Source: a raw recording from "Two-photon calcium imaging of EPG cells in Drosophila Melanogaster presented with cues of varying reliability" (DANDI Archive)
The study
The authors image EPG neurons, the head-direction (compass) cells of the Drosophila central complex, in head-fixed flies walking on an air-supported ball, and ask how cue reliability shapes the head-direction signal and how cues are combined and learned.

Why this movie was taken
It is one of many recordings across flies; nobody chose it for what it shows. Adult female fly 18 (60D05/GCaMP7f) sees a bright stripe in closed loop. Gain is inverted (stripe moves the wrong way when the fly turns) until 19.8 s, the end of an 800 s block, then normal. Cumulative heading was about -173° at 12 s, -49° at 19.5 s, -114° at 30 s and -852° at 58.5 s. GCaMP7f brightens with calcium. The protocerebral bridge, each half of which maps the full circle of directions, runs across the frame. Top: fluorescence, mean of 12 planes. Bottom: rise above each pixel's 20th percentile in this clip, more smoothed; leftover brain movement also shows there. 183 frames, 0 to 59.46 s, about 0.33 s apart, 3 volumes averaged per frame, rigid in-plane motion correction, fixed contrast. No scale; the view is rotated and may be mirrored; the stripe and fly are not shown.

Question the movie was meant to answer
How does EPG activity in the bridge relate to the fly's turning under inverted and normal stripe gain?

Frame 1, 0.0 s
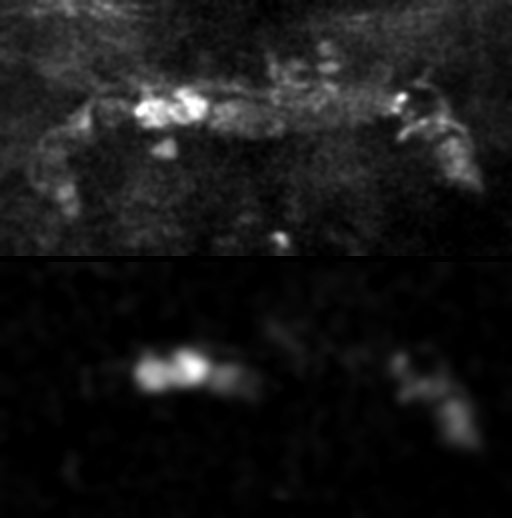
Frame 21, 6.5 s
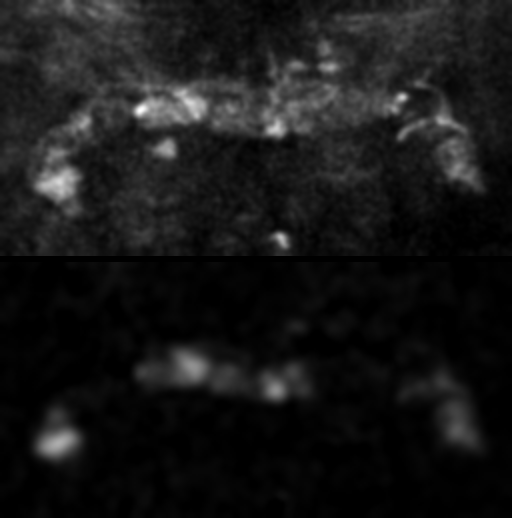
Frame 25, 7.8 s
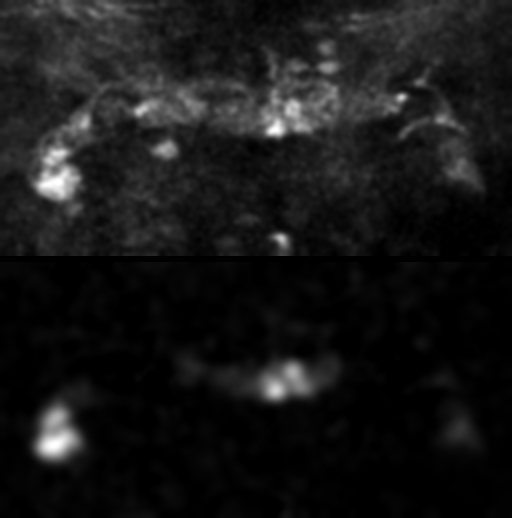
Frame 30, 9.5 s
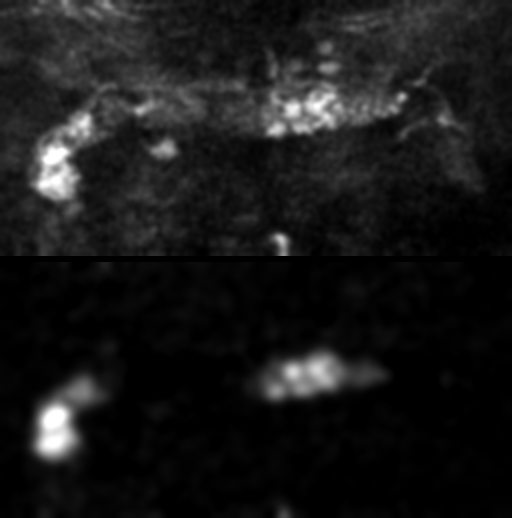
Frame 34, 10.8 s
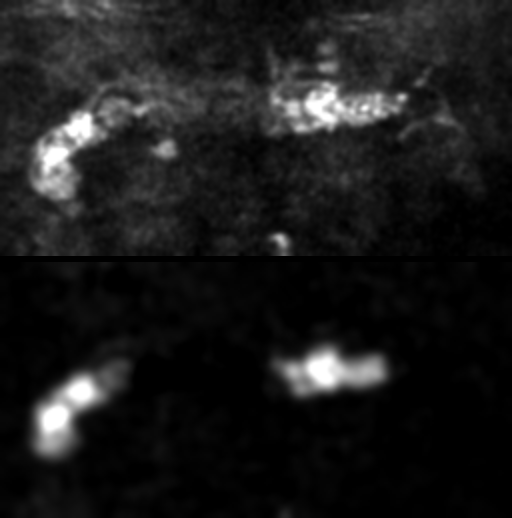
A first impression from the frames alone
The bump keeps the sign of the fly's own turning after nearly 800 s of inverted stripe gain, and the sign does not flip at the switch. Seen with the supplied headings: the bump advances while the fly turns negative before 12 s. It retraces nearly four glomeruli through the map's seam around the fly's roughly 140° positive turn, and after 19.8 s it again advances with negative turns. A bump tied to the stripe by one fixed map would have reversed its relation to turning at the switch. The notes say several other flies flipped under inversion, so this fly may weight self-motion unusually strongly. Inference: PEN drive dominates, perhaps because a consistent visual map never formed or because vision was relearned to agree with self-motion.

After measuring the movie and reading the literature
One fly's compass follows turns despite reversed stripe
Near the end of about 13 minutes with a stripe that moved the wrong way, the compass signal of one fly (of four seen at that stage) moved with the fly's own turns rather than with the stripe, as the source paper already reports for some individuals; why it did so cannot be told from this clip.

The cause cannot be tested here: fly 18's early inverted block and darkness block are not in the clip. What follows concerns one fly and one excursion, out of four flies seen at the end of inversion.

The compass bump should move opposite to the fly's heading, the sign used in the paper and seen at normal gain in all five other flies. Inverting the stripe sets vision against self-motion. In the last 20 s of fly 18's 800 s inverted block the bump moved +187° as the fly turned -173°, then returned when the fly turned back. The offset is tighter to heading (R 0.80) than to the stripe (0.30), and seven decoders agree. Borrowed headings do as well in 2.7% of cases overall, up to 6.1% by donor fly. Against it, the bump stood still for the first 6 s while the fly turned about 68°, and it lagged by about 1.5 s.

The claim after the switch is overstated. From 21 to 30 s the fly turned -67° and the bump slipped backwards by 46-61°. From 33 to 44 s it advanced as claimed. Three jumps are unreadable. Over the whole period heading R is 0.53, lower than for the opposite sign (0.62).

Among the other flies at the end of inversion, 0 of 3 show the effect clearly: one leans that way but tracks poorly, one is ambiguous, one follows the stripe. Two of two follow the stripe early in inversion. This fits the paper, where some individuals come to track heading and others do not, and the remapping index rises through the block. The finding is therefore an instance of a published result.

Relearned vision and self-motion dominance predict the same sign before the switch and part afterwards. The 10 s stall leans toward relearning. But turn-matched windows remove most of the apparent deficit in tracking (median R 0.77 against 0.81-0.89, few matched windows), the worst tracking came late, and flies 27 and 21, weakly heading-leaning, track well after the switch. I hold relearning at about even odds and the aftereffect at one in ten.

Repeated frames, movement, saturation and drift are excluded. Volume averaging and 1.5 s heading samples limit the reading of lag and jumps but would not make the slow reversal. The 20 s excerpt may not represent the block. The useful follow-up is remapping index against early post-switch accuracy in all 14 flies, matched for turning.

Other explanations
1. Self-motion dominates and the stripe is weakly weighted, with no relearning (about 0.33). For: loose, lagging tracking and slips in both epochs. Against: the paper's darkness comparison, which could not be repeated for this fly.
2. A drifting or sticky bump that matched heading by chance in one excursion (about 0.12). For: 2.7% overall and up to 6.1% by donor fly; fly 21 scores a similar 4.1% with poor tracking; a still bump at 0-6 s; movie picked afterwards. Against: both legs and the reversal fit (6-12 s R 0.94, 12-19.8 s R 0.80).
3. The original visual map still drives the bump (about 0.03). Against: stripe-sign R 0.30 over the inverted period.
4. Imaging artefact, averaging or heading-clock error (about 0.02). Against: a check checks; seven decoders agree; the same decoding recovers both signs in other movies.

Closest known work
Nearest: PMC12321575 (opened in passages): same dataset, protocol and result across 14 flies, as whole-block statistics. Nothing in the main claim is left as new; only the first seconds after return to normal gain are not described in the passages read.
PMC9729112 (opened, passages only): dopamine and head-direction plasticity; no inverted-gain result in the passages seen; cites Fisher 2019 and Kim 2019, neither opened.
PMC12724720 (opened, passages only): bump-cue offset can be entrained optogenetically; an offset shift, not a sign inversion by behaviour.
PMC11065082 (opened, passages only): model of path-integration gain recalibration in rodents, evident after landmarks are extinguished; not inversion of a visual map.
PMC5440168 (search result only): neurons carrying self-motion to EPGs; mechanism for rival 1.

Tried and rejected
Unwrapped bump totals after 31 s: three jumps of about 120-180° have unreadable direction. The raw post-switch contrast (R 0.53 v 0.94, 0.94, 0.83) as proof of relearning: with turning matched it shrinks to median 0.77 v 0.81-0.89 in overlapping 10.5 s windows, with few matched windows, and fly 18's collapse (0.22-0.52) is late, not at the switch. Post-switch increment correlation (r = -0.18, slope -0.30) is too weak. Bump strength (0.66 before, 0.64 at 20-30 s, 0.51 later) and width (128°, 117°, 137°) show no diagnostic change. 9 s heading slips: fly 18 median 27° before and 61° after, other late-inversion flies 49-111° before and 17-41° after; turning differs too much to decide.

